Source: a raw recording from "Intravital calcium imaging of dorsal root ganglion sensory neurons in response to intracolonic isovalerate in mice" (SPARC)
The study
The authors image the intact, surgically exposed L6 dorsal root ganglion of isoflurane-anaesthetised NaV1.8-GCaMP6s mice by confocal microscopy, with the spine stabilised and a rectal catheter for drug delivery. They test whether isovalerate (200 μM) in the colon affects sensory neuron activity and whether serotonergic signalling is involved, using males and females, with or without the 5-HT3 receptor antagonist alosetron given 10 minutes earlier.

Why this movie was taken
It is one of many recordings, one animal from the alosetron plus isovalerate enema group. Grey is GCaMP6s in NaV1.8 neurons (brighter when calcium rises). Single panel, 512 × 512 pixels, 1.66 µm per pixel (about 850 µm across); 455 frames from 0 to about 922 s, so about 2 s per frame, although the dataset notes say 1 frame per second. Which protocol step this file covers and when the enema is given are not recorded. Lightly smoothed, gamma 0.7, one contrast for the whole movie, set separately for each movie, so brightness cannot be compared between movies. Movement is not corrected, so shifts in position or focus can look like intensity changes. It was not chosen for what it shows and may be uneventful.

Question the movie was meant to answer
Does calcium in L6 sensory neurons change during the recording in a male mouse of the alosetron plus isovalerate group, and if so in which cells and when?

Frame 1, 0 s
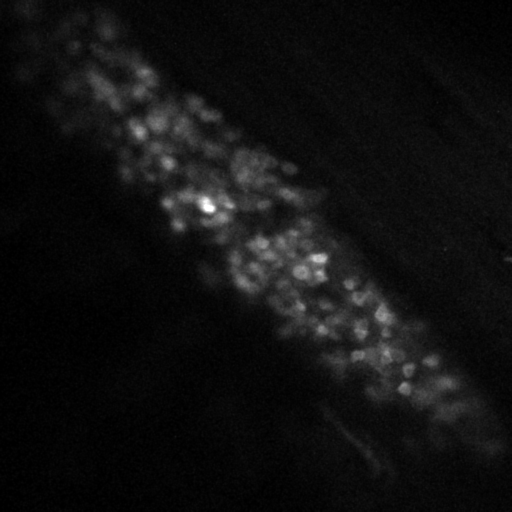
The L6 ganglion holds the cell bodies of sensory neurons whose axons split, one branch running to peripheral targets such as skin, muscle and pelvic organs including the colon, the other to the spinal cord. NaV1.8 marks mostly nociceptors, and the labelled somata here, many roughly 20–25 µm across, fit that small-to-medium class. When spikes invade a soma, voltage-gated channels admit calcium and GCaMP6s brightens, then fades over seconds. Only a minority of L6 neurons are expected to supply the colon, and nothing here identifies them.

From other work, isovalerate, a microbial metabolite, can drive enterochromaffin cells to release serotonin, which excites nearby afferent endings through 5-HT3 receptors. Alosetron should block that step, so the experiment asks what response, if any, remains.

Most neurons now show low to moderate signal, consistent with a largely quiet ganglion under isoflurane. Several have a dimmer centre, as expected when GCaMP6s stays out of the nucleus, which argues against widespread damage. One or two touching somata midway along the ganglion are far brighter, and a smaller cluster farther along is moderately bright. They may be firing, but high expression, chronically raised calcium or injury would look the same in one frame; only change over time can separate these.

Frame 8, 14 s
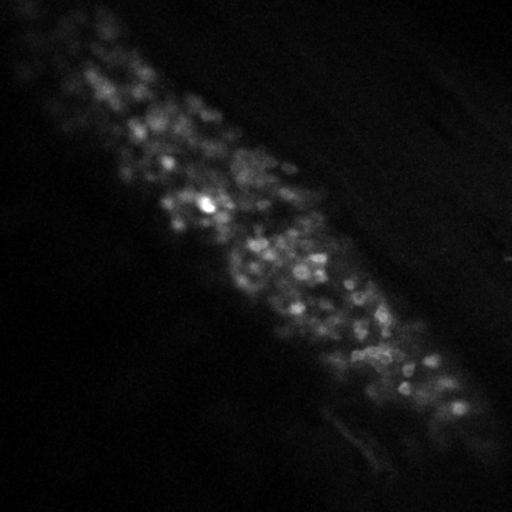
Individual neurons are firing briefly and at different times, while most of the ganglion stays quiet. A soma at the ganglion's edge, in the far half, jumps within one frame by 2 s, is still high at 4 s and is back near its starting level by 8–10 s. A short burst of spikes would produce this fast rise and slower fall as calcium enters, then is pumped out or buffered. Its immediate neighbour stays steady.

Others follow in turn. A near-half soma more than doubles its GCaMP6s signal at 4 s, a far-end soma rises about fourfold at 6 s and is nearly back by 10 s, and a small soma bordering the mid-ganglion cluster peaks at 10 s. By 14 s several more have brightened, including one mid-ganglion and one near the tapering far end. The ganglion shifts by less than half a micrometre between frames, so movement cannot explain these separate rises.

The very bright pair stays bright throughout, which favours high expression or chronically raised calcium over a brief burst. The scattered timing looks more like spontaneous or surgery-related firing than a shared colonic drive, though the enema time is unknown.

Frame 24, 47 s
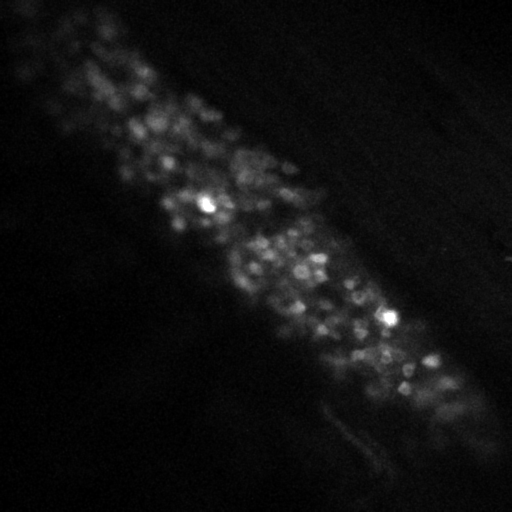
One neuron at the ganglion's edge, in the far half, is firing strongly. Its soma shows only a small blip near 38 s, leaps at 42 s and is intensely bright by 44–47 s, probably from a long spike burst that opened voltage-gated calcium channels. It sits exactly where the edge soma fired at 2 s, so this is repeated bursting by one neuron. The cell touching it stays level during this burst, but had fired its own brief discharge near 16 s.

The far-end soma that was bright at 14 s has faded by 22 s, a brief transient. A mid-ganglion soma bright by 16 s instead holds its signal for about 10 s and then clears slowly until past 40 s, so it fires longer bursts. The other bright mid-ganglion soma discharges again near 35 and 43 s, so its flicker is repeated firing. In the cluster, another neuron rises and falls every 15–25 s. On the near side of the persistent bright pair, a soma dims until about 36 s and is brighter again at 42–47 s.

The pair itself does not decay. Nothing yet resembles coordinated recruitment, and these signals cannot be assigned to colonic afferents or to an alosetron effect.

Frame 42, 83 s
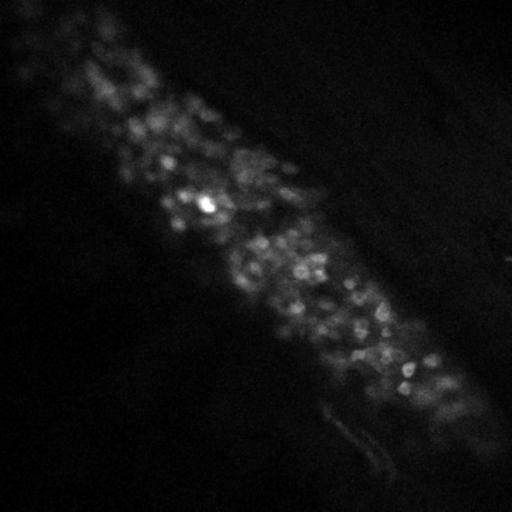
The edge neuron that fired from 42 s is clearing its calcium while firing passes to other single cells. Its GCaMP6s signal is lower at 53 s, lower again at 59 s and near background by 65 s, leaving the touching neighbour visible at its usual level. The signal stays above half its peak for about 16 s, against 4 s for the event at 2 s, probably because a longer burst loaded more calcium for pumps and mitochondria to remove, or because spiking continued as the signal fell.

A mid-ganglion soma toward the opposite side, the one that was flickering earlier, discharges near 61, 69 and 77 s, the last being the strongest. The signal never quite returns to baseline between peaks, as a train of bursts a few seconds apart would produce. The small soma bordering the cluster fires again at 53 s. At 83 s a small far-end soma nearly doubles its signal around a dark nucleus; the cells around it hold their places and brightness, so this is probably a true discharge.

The bright pair does not decay. Firing remains sparse and staggered, with no sign of shared colonic drive.

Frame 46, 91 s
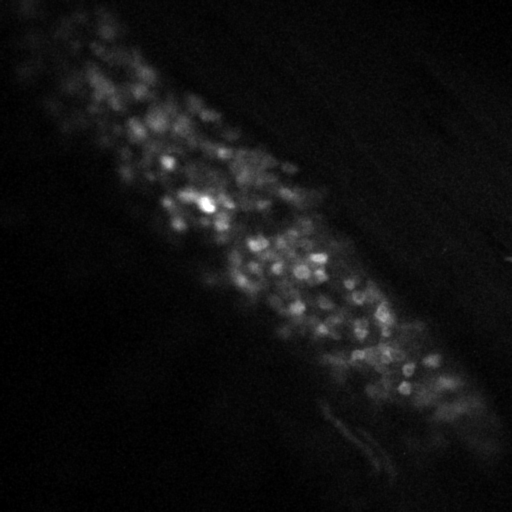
More neurons are now discharging within a few seconds of each other than in any earlier interval, though they are still staggered. At 85 s GCaMP6s rises in a soma on the near side of the persistent bright pair, perhaps the one suspected of firing before, and in two somata in the mid-ganglion cluster. The first peaks near 87 s and is fading by 91 s. One cluster cell also peaks at 87 s, while the other is already declining. Another soma beside the pair and one on the opposite edge brighten at 87 s, and two more cluster cells at 91 s.

Neighbouring cells hold steady and the rises begin at different times, so a common focus shift is unlikely to explain them all. The far-end soma seen at 83 s drops by 85–87 s while its neighbour stays bright, which supports a real transient there.

This could be the start of a shared afferent drive, or chance clustering of spontaneous firing. Without the enema time or colonic labelling, neither isovalerate nor incomplete alosetron block can be inferred.

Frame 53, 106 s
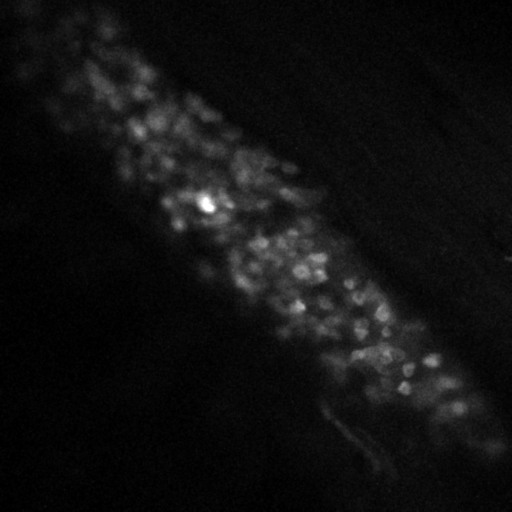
The cluster of discharges is ending: the neurons that fired at 85–91 s are clearing their calcium, and firing is again confined to scattered cells. GCaMP6s in the opposite-edge soma and in the somata touching or beside the persistent bright pair falls close to its surroundings by about 95–97 s. The soma on the near side of the pair takes until about 102–104 s, probably because a longer burst left a larger calcium load or because it kept spiking.

Other neurons join separately. A small soma bordering the mid-ganglion cluster peaks at 97 s, its third discharge after 10 and 53 s, so it fires at similar intervals. A near-half soma rises around 100 s, about 33 s after its previous rise. A mid-ganglion soma that had dimmed by 101 s brightens again at 104 s. At 106 s a far-end soma lights up in the same place as the one that fired at 14 s; the ganglion is not shifting, so it is probably the same neuron.

The overlap at 83–91 s was brief and only about as large as independent repeat firers could produce by coincidence. Without sustained recruitment, a shared drive is not supported, though one short shared input cannot be excluded.

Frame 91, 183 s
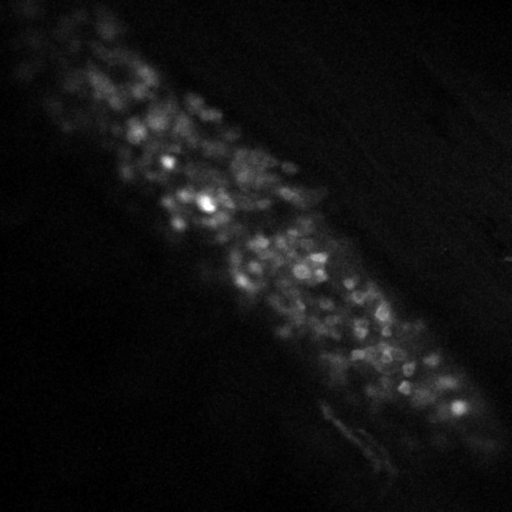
Some neurons prove to be regular repeat firers, each keeping its own interval. The far-end soma that lit up at 106 s clears its calcium by about 118 s, then fires again at 183 s in the same place, its third discharge after 14 and 106 s. A near-half soma fires at 130 and 162 s, keeping a spacing of about 32 s since the first minute, and the small soma bordering the mid-ganglion cluster fires at 150 s, some 45–55 s after its last. A cluster neuron cycles every 15–25 s. Such steady, unmatched rhythms suggest that each cell, or its own receptive ending, sets its pace.

One cluster cell begins a longer burst near 106 s and is still fading at 132 s; it too repeats, after 14 s. In the far half, the soma that fired at 83 s discharges much more strongly at 146 s and clears within about 15 s. A soma on the near side of the persistent bright pair is moderate at 156 s, dim at 171 s and intense by 183 s, probably from a stronger spike burst.

Most neurons stay at baseline and the pair stays bright. Rhythms that were running from the first seconds fit ongoing discharge rather than a new colonic drive.

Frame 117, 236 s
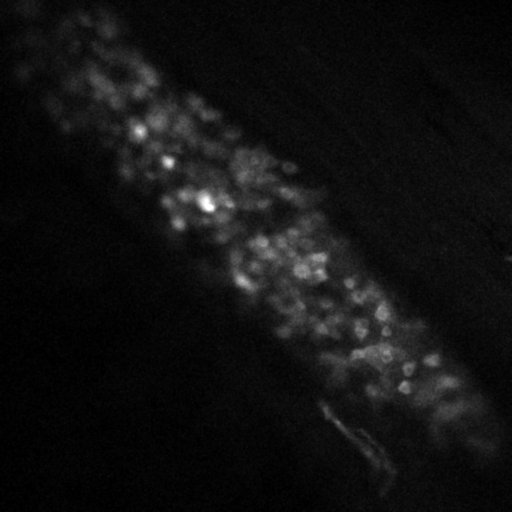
Two near-half neurons shift to higher calcium while others keep firing in turn. The soma on the near side of the persistent bright pair, intense at 183 s, stays well above its earlier level through 236 s, wavering as it goes. A single spike burst should have cleared by then, so it needs repeated or ongoing firing, or impaired calcium clearance. A soma nearer the near end starts to climb at almost the same time, from about 178 s, and has roughly doubled by 236 s. This could be a local change in excitability or in a shared receptive field, but two cells are too few to tell.

By contrast, the far-end soma loses its GCaMP6s signal by about 193 s, as a brief discharge would. A mid-ganglion soma brightens at 199–201 s and fades gradually after 211 s, its third long burst about 90 s apart. Farther along, the small cell that fired at 77 s is faintly brighter at 201 and 227 s, now firing more weakly.

In the cluster, one soma keeps brightening and dimming about every 18 s while its touching neighbours hold steady, so this is rhythmic firing. Most neurons remain quiet, with no shared recruitment.

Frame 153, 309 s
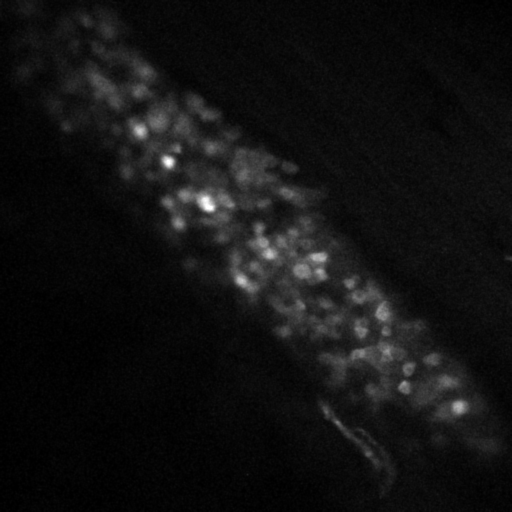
The far-end neuron has just discharged strongly again. Its soma blends into a dim patch of cells through 305 s and is intensely bright by 309 s, while nearby somata hardly change. It is in the place that fired at 14, 106 and 183 s, so one repeat firer is likely. A mid-ganglion neuron in another of its long bursts and the small soma bordering the cluster, which fires every 45–55 s, happen to be active with it. Their separate rhythms make this overlap look like coincidence.

Other discharges come singly. A soma touching the bright pair peaks sharply at 262 s and clears by 270 s, and one in the far half fires at 288 s. In the mid-ganglion cluster, one soma is bright at 248 s, dim at 260 s, bright by 284 s, lower at 297 s and up once more: it is cycling roughly every 18 s, and its touching neighbours do not follow.

The soma on the near side of the pair has held its signal high since 183 s, strengthening the case for ongoing firing or impaired calcium clearance. The soma toward the near end also stays raised. From about 290 s a small soma close to both steps up to roughly twice its level, so slow change is confined to a few near-half cells.

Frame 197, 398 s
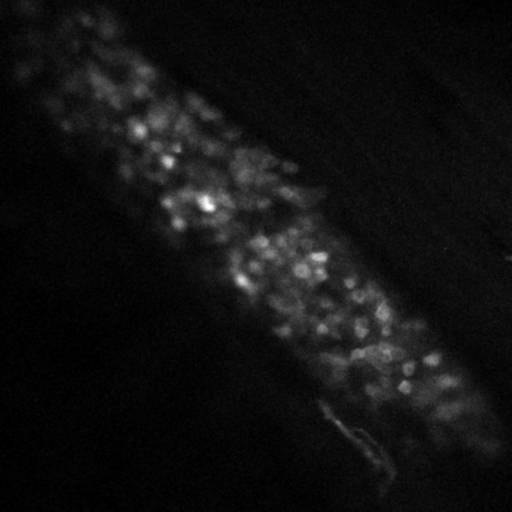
The far-end neuron's strong discharge is over, and a few neurons elsewhere keep firing in turns. Its GCaMP6s signal has gone by 323 s and stays low to 398 s, so the burst was brief. The small soma bordering the cluster also clears, and fires again near 366 and 404 s; its mid-ganglion companion falls, then starts another long burst near 372 s. Each has returned to its own interval, which argues against a sustained shared drive at 309 s.

One neuron has joined. A soma near the opposite edge, almost silent until 305 s, rises at 308–314 s and bursts again at 339, 355 and 392 s. A new burster is what a delayed drive might recruit, but it is a single cell.

The cluster cell continues to cycle, dipping near 346, 370, 382 and 391 s with peaks between, while the cells touching it hold steady. Nearer the far end, a small soma fluctuates and is clearest around 394 s.

The soma on the near side of the bright pair now wavers, lower at 323 and 353 s and higher at 339 and 384 s. It can evidently clear calcium, so repeated bursting fits better than impaired clearance.

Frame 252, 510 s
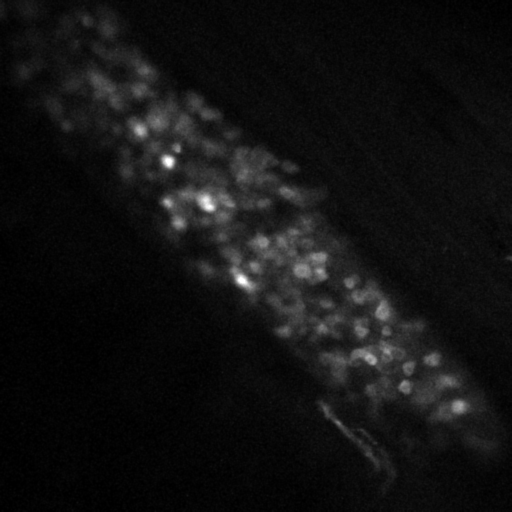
Regular, independent firing continues, and the far-end neuron discharges twice. Its soma, within a dim patch, peaks at 412 s and again at 508–510 s, about 100 s apart and in the same place as its earlier bursts. A smaller soma farther toward mid-ganglion fires at 506–510 s. Most cells around them hold steady, so spike bursts are more likely than a focus shift.

The soma on the near side of the persistent bright pair is high to around 435 s, dims by 455–473 s, then climbs to its brightest of the interval at 510 s. This second cycle strengthens the case for repeated bursting with working calcium clearance. In the mid-ganglion cluster, one cell keeps cycling every 15–25 s, so its calcium falls and recovers many times in this interval. A neighbour makes one long burst from about 449 to 485 s, near its usual spacing of 80–90 s, and the small border soma fires near 404, 449 and 493 s. The newly active soma near the opposite edge bursts repeatedly.

None of these cells is in step with another. This independent timing suggests that each rhythm arises in the cell itself or at its own ending, not from shared colonic drive.

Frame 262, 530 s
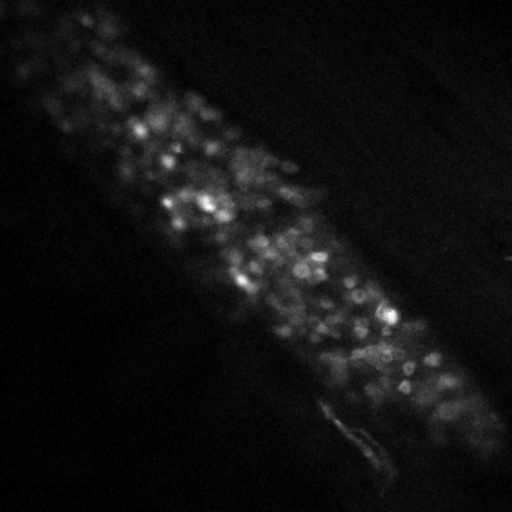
The edge neuron in the far half has fired again. Its soma is inconspicuous at 526–528 s and intensely bright by 530 s, while the cell touching it keeps its outline and level. It is in the place that discharged at 2 s and from 42 s, so it can burst after long quiet periods.

The far-end soma that lit up at 510 s has lost most of its GCaMP6s signal by 514 s, and the smaller soma has lost about two thirds of it. Such fast loss suggests only a few spikes, with prompt calcium clearance.

The strongest lasting change is in a soma touching the far side of the bright pair. Its signal climbs steadily from 512 s and more than doubles by 524 s, then stays high, as prolonged firing or calcium entry would produce. The repeat burster on the pair's near side peaks to about 518 s, then falls, again clearing its calcium. In the mid-ganglion cluster, the cycling cell is bright by 516–520 s, dips at 524–526 s and rises again at 530 s, while a neighbour brightens only around 526 s.

These changes in opposite directions argue against a common focus shift and still fit independent firing rather than shared colonic drive.

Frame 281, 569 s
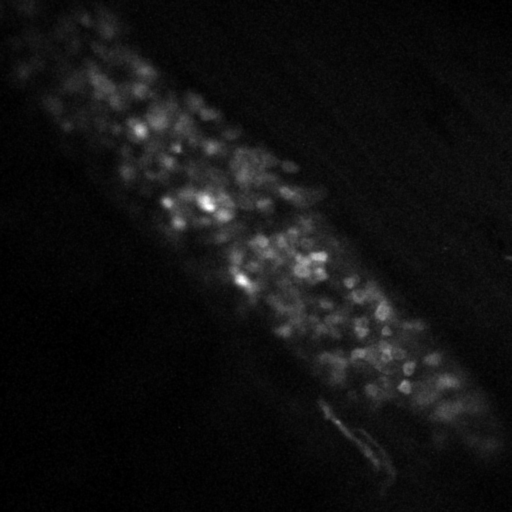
The edge neuron is completing another burst and clearing its calcium while firing passes to other single cells. Its GCaMP6s signal stays intense through 540 s, is falling by 542 s and is near background by 548–550 s, again leaving its touching neighbour visible. It stays above half its peak for about 14 s, close to the 16 s of the burst from 42 s, with pumps and buffers restoring calcium each time.

Several discharges overlap its start: a far-end soma peaks sharply at 534 s and fades over the next 15 s, a mid-ganglion cluster cell begins a long burst at about 530 s, and the small soma bordering the cluster fires at 532 s. The last two are due at their usual intervals, so coincidence among repeat firers can account for much of this overlap. The cycling cluster cell is low at 542 s, recovers by 548 s and is bright at 569 s, when a soma touching it also lights up.

The soma touching the far side of the bright pair, raised since 512 s, peaks near 545 s and loses only part of its signal by 569 s, far slower than the others. The near-side burster has dimmed by 569 s. Most neurons stay quiet, so colonic drive or an alosetron effect still cannot be inferred.

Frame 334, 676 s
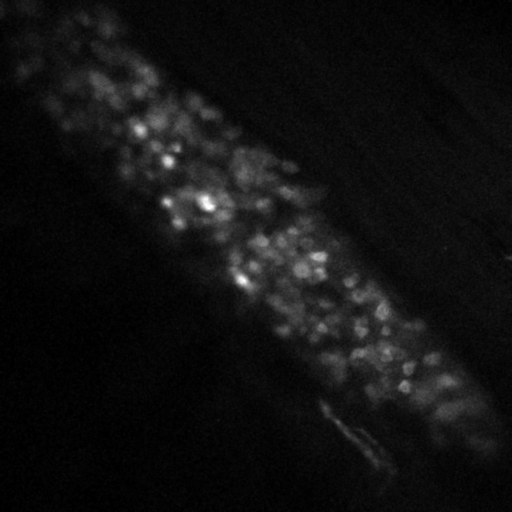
Several neurons discharge between about 607 and 621 s, after which most clear their calcium. The touching pair in the mid-ganglion cluster had separated by 587 s: one lost its signal and the other stayed visible. Three neurons, including the far-end repeat firer, discharge at 595–600 s. Then GCaMP6s rises near 609 s in the near-half burster, in a soma across from it and in a mid-ganglion soma starting its usual long burst, and near 617 s in the small soma bordering the cluster and in another cluster cell. Most fade by 640–658 s while the bright pair hardly changes.

The near-half soma is low at 658 s and intense at 676 s, which points to repeated bursts. A small soma at the ganglion's margin fires at 607 s and again at 678 s. The cycling cluster cell dips near 630 and 648 s, then stays raised from about 651 s, so its firing has become more continuous. The soma touching the far side of the pair, bright since 512 s, is still slowly losing its signal.

The onsets spread over 10 s or more, and regular firers account for several of them. This overlap is no larger than independent firing would often give, so brief shared input is possible but not needed.

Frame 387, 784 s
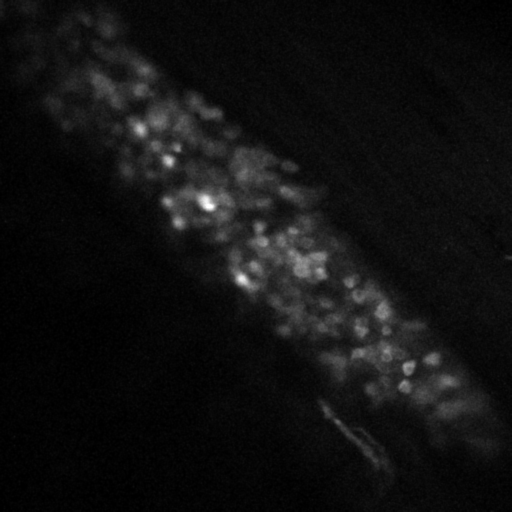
Single neurons keep discharging in turn, and the loose clustering near 610–621 s has not grown into lasting recruitment. The far-end repeat firer is strongly bright at 695 s and lost among its dim neighbours by 713 s, so pumps and buffers cleared a short burst. A mid-ganglion soma is in another of its long bursts from about 697 s and fades after 721 s, and one at the far-half edge is brighter near 747 s and drops by 766 s. The small soma bordering the cluster fires at 703, 743 and 784 s, about every 40 s.

In the mid-ganglion cluster, the cycling cell holds high GCaMP6s only to about 698 s. It then resumes its rhythm, dipping near 704, 725, 758 and 784 s and recovering between, so continuous firing has given way again to separate bursts. At 784 s a touching neighbour brightens during one of these dips, so the two cells are not firing together. Toward the far end, the soma that fired at 146 s rises at 784 s while its close neighbour stays steady, so local firing is likelier than a focus shift.

The persistent bright pair still stands out. This late activity remains staggered, giving no clear sign of a shared colonic drive.

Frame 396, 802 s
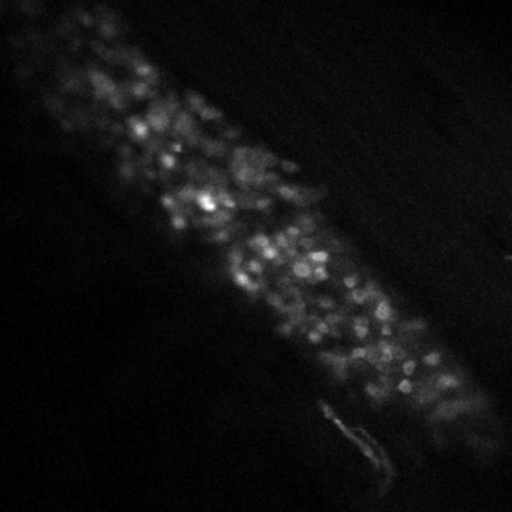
Firing passes between single neurons, and the cycling mid-ganglion cell keeps its rhythm. Its GCaMP6s signal is raised at 788–792 s, lower at 796–800 s and high again by 802–804 s, while the two cells touching it change much less. Spike bursts with calcium partly cleared between them explain this better than a focus shift, and it is the pattern this cell has shown since the start.

Across the same cluster, another soma is unremarkable through 796 s, then lights up by 800–802 s. This is the neuron that makes long bursts 80–100 s apart, last seen to start near 697 s, so it is firing on schedule. A small soma farther along, at the ganglion's margin, brightens at 802 s, about a minute after its last discharge, and one beside the persistent bright pair rises modestly; the modest rise still needs to decay to count as a firm transient. The two somata that rose at 784 s have faded, the cluster-border one by about 792 s, supporting brief discharges there.

The bright pair is little changed. These late rises overlap but belong to cells with different intervals, so they again fit independent firing rather than shared colonic drive.

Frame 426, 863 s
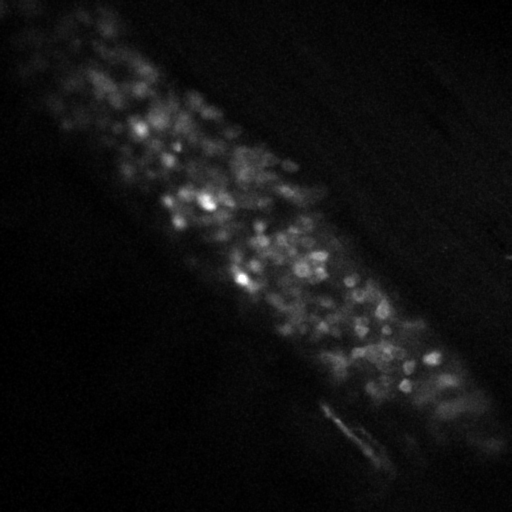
A far-end neuron fires a strong, brief burst while other single cells discharge on their own schedules. Its soma, steady since the start, is at its usual level at 816 s, intensely bright at 820–824 s and only slightly raised by 832 s. Calcium entered and was largely cleared within about 15 s, and the cells around it barely change, so a focus shift is unlikely. The other far-end repeat firer, a different cell, discharges near 835 s. A nearby soma is bright at 812–822 s, dim by 843 s and bright again at 853–863 s, probably separate discharges.

At the ganglion's margin beside the mid-ganglion cluster, another soma falls by about a third from 812 to 828 s, recovers by 845 s and then steps up at 857 s to its highest level. Bursting that pauses and resumes would produce this. The small soma bordering the cluster fires at 824 s and again at 863 s, 39 s apart, clearing fully between.

The small marginal soma that rose at 802 s is dim by 812 s, and the cluster cell that lit up at 800 s is fading by 822 s, so both were transients. The bright pair persists, and the staggered timing again gives no sign of shared colonic drive.

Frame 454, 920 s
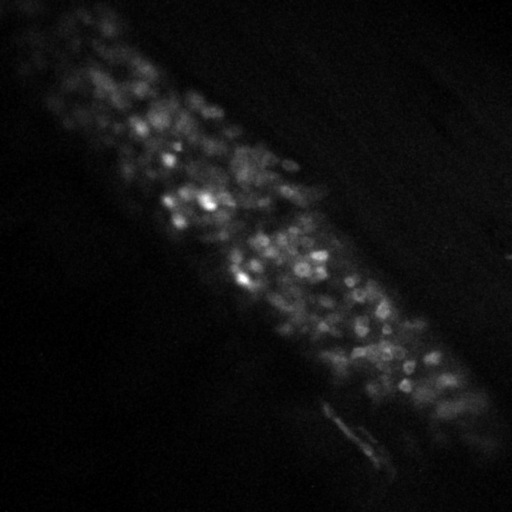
Repeat firing in single neurons continues to the end of the recording. The small soma bordering the mid-ganglion cluster loses its GCaMP6s signal by 873 s, stays dark through 892 s, fires again at 902 s and is gone by 920 s, keeping its spacing of about 40 s. A soma close by brightens at about 875 s and stays up through 902 s before weakening, another of its long bursts. The cluster cell cycles on, dipping near 872 and 896 s.

On the near side of the persistent bright pair, one soma is high at 873, 892 and 920 s with dips between, fitting recurrent bursting with working calcium clearance. The marginal soma beside the cluster, which stepped up at 857 s, stays at more than twice its starting level, so its firing or calcium load is sustained. The far-end soma bright at 863 s drops by 873 s and rises again around 892 s.

The pair stays brightest but has dimmed by nearly a fifth since about 100 s, so high expression or chronically raised calcium remains likelier than bursting. Overall, a small set of cells fires on individual rhythms that began in the first seconds. With no enema time, colonic label or control here, that cannot show whether alosetron blocked a response.

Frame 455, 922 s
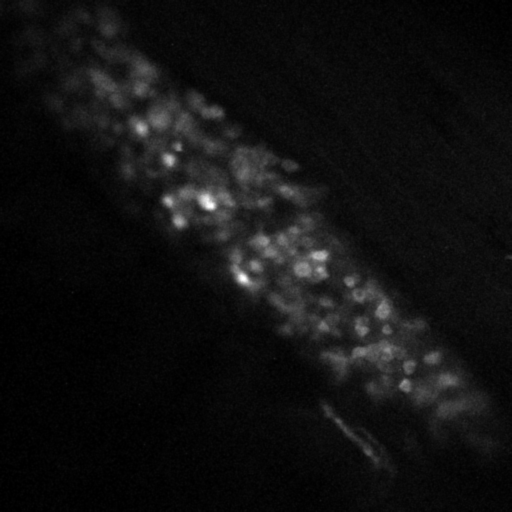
One neuron is starting a new discharge as the recording stops. A near-half soma at the ganglion's edge is at baseline to 918 s, brighter at 920 s and about twice its baseline GCaMP6s signal at 922 s. It made similar brief discharges earlier in the movie, the last near 785 s, so this is probably another of its bursts, cut off before calcium can clear.

The somata already raised at 920 s, including the recurrent burster on the near side of the persistent bright pair and the marginal soma beside the mid-ganglion cluster, keep nearly the same signal. That fits calcium being cleared over several seconds, so one frame is too short to show whether they are still spiking. The rest of the ganglion does not visibly change.

The recording therefore ends as it ran, with a few independently active neurons among mostly quiet ones. Calcium does change in this animal, but ongoing or surgery-related firing could explain it, and any link to isovalerate or alosetron remains untested here.

